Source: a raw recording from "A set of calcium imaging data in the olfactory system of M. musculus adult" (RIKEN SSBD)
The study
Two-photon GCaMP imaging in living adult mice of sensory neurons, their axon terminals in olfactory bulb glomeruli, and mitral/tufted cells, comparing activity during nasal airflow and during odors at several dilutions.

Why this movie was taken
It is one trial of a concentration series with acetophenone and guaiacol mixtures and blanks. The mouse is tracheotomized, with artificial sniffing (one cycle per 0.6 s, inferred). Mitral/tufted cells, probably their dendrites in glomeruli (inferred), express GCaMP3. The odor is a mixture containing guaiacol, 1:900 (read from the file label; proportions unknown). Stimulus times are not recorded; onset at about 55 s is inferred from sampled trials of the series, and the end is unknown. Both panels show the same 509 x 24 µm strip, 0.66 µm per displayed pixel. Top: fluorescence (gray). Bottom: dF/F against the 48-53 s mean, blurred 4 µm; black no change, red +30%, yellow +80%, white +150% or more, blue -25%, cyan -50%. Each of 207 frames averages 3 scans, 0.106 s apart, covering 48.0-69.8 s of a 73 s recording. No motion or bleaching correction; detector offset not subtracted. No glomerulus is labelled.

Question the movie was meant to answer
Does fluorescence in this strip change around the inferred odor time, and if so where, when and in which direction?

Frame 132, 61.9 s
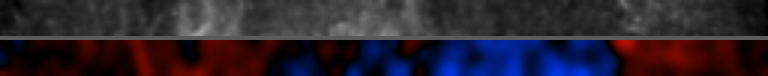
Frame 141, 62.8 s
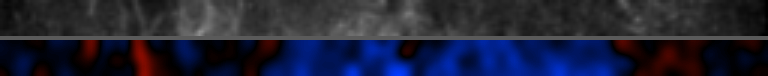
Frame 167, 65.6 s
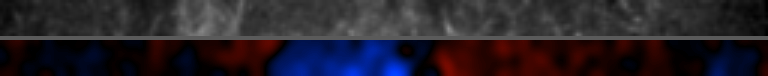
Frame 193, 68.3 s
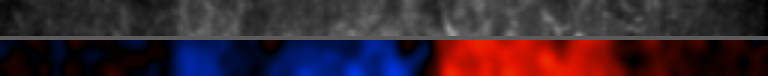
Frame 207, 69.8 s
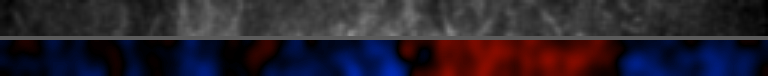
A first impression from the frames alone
Lasting suppression appears only where a strong odor response meets an existing airflow rhythm. Seen: the first responder and middle group, with pre-odor cycling of about 13% and odor peaks near 100% or more, drop to a flat level about 10-13% low. The far left, strongly excited but with almost no pre-odor rhythm, returns only to about baseline. The left neighbour, rhythmic but more weakly excited, keeps cycling without a comparable lasting dip. Inference: the dip may equal the airflow-evoked part of baseline calcium, removed by activity-dependent adaptation. The notes treat each group separately and do not draw this cross-group rule, which rests here on only four groups.

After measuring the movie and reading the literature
Strong odor responses can silence the sniff rhythm
In one mouse, smell-circuit territories that brightened with every sniff and then responded strongly to odor stopped following the sniffs for a second to several seconds (9 of 9 cases), and their signal fell by roughly the size of the lost rhythm; why is untested.

The tests that would settle the cause, an airflow-off recording, imaging of the sensory input and a block of inhibition, cannot be run here, and the source paper could not be opened. What follows is from one mouse, one strip, four odor trials and one blank.

Air drawn through the nose every 0.6 s makes many glomerular territories flicker. The first reader saw two territories sitting below baseline after odor and proposed that this needs both strong excitation and an existing rhythm. In the main trial the middle group fits: from a 13% rhythm and a peak near 100% it falls to about -11%, almost without cycling. The first responder fits only briefly. It loses its rhythm and sinks below baseline while neighbours still respond, then restarts at 63.4 s and climbs to +18%.

Judging arrest by rhythm alone, 10 of 16 rhythmic territory-trials arrested after odor: 9 of 9 with peaks above 90%, 1 of 7 with weaker peaks, and 0 of 4 in the blank. So strong excitation predicts arrest well. 'Only' is too strong: the middle group in 1:8100 acetophenone peaked at 21% yet fell to -15.6%. 'Lasting' is too strong as well: arrests ran from little over a second to the end of the record, and the middle group in 1:100 guaiacol arrested only late, at about 68 s.

Arrested windows averaged 0.87 +/- 0.24 of the pre-odor rhythm below baseline; the minima, a flattering choice, gave 1.02. The decay of about 0.35 s predicts 0.90-1.00 if sniff-locked pulses stop. That agrees with loss of ongoing drive to a floor, but proportionality is weak: r=0.61, p=0.060; rank p=0.20; shuffle p=0.022. One territory fell 1.57 times its rhythm. The first responder lost its rhythm during odor while still 5-20% above baseline, and moderate dips also occurred with rhythm kept, including in the blank.

Display and processing do not produce the arrest: neighbouring territories keep cycling, image shift is below half a pixel and averaging costs about 5% of the rhythm. Detector offset does distort comparisons between territories, so the non-rhythmic far left proves nothing; it has 1-3% to lose, like its change in the blank.

Adaptation of sensory input and inhibition in the bulb both remain possible. Post-odor suppression of excited glomeruli is published (PMC13066794), and detectable suppression is known to depend on baseline activity (PMC6597857). What I did not find stated is the arrest of sniff-following in strongly excited territories with a dip of about the rhythm's size. This is a new case of a known kind.

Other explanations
1. Reader's rule, strong odor response plus rhythm. As a sufficient condition in this strip about 65%: 9 of 9. As 'only', about 25%: MID Acp8100 peaked at 21% yet fell to -15.6% with rhythm at 0.22-0.25. MID Gua100 peaked at 106% but cycled near baseline until about 67 s and arrested late. RT Acp8100 was lowered during odor (-8.7%, rhythm 9.7->4.3) without excitation.
2. A statistical interaction: not supported. R2 0.571 rhythm, 0.710 with peak, 0.711 with interaction.
3. Lateral or feedback inhibition: about 35% as contributor. For: MID Acp8100 dips after a strong response in adjacent LN; LN Acp8100 falls beyond its rhythm. No direct test.
4. Sensory adaptation or depressed input: about 50% as contributor. For: FR loses its rhythm during odor. No direct test; the FR overshoot is unexplained.
5. Detector offset: partly produces the cross-territory pattern. dF/F is shrunk more in dim FL (gray slope 2.56 versus 1.66 in MID), and rhythm and dip scale together. Gray-based FL dips are -6 to -11%. FL dip/rhythm is 1.0-1.8 but the blank gives 1.1, so FL neither supports nor refutes. Ratios within a territory survive in gray.
6. Motion, focus, bleaching: <5% for the arrest; a few percent of slow drift is possible. Airflow stopping: <2%, since neighbours keep cycling.

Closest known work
Nearest opened: PMC13066794 (passages read). Thy1-GCaMP6f mitral/tufted glomeruli, awake mice, 5 s odors including acetophenone: glomeruli excited during odor are suppressed after offset, and others become active. Same: post-odor suppression of excited glomeruli. Differs: passages read do not relate it to the pre-odor sniff rhythm. Left as possibly new: arrest of the rhythm in 9 of 9 strong cases and a dip about the size of that rhythm.
PMC6597857 (passages read): artificial inhalation; detectable suppression depends on baseline activity, the same floor idea. Differs: single cells at 0.25 Hz.
PMC8059884 (passages read): suppressive mitral/tufted responses nearly always accompany reduced glutamate. Differs: during odor.
PMC4585128 (passages read): glomerular odor responses reduced for minutes after 30 s odor. Differs: odor responses, not ongoing rhythm.
PMC8474650 (passages read): bulb adaptation to repeated pulses.
PMC5719977 (passages read): mitral adaptation to background odor.
PMC7378796 (passages read): sniff-locking without odor.

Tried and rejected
- Lasting flat dip in FR of the main movie: rejected (restart at 63.4 s, overshoot).
- Interaction term: adds nothing.
- Dip/rhythm at the selected minimum as the main number: replaced by windows chosen on rhythm alone (1.02 falls to 0.87).
- Dip proportional to rhythm: only weakly supported (p 0.02-0.20 by test used).
- Cross-territory and column-wise correlations: not relied on, because detector offset scales rhythm and dip together.
- FL as an exception: expected dip of 1-3% cannot be told from the blank.
- LN decay fits: unusable (floors -58 and -96%).

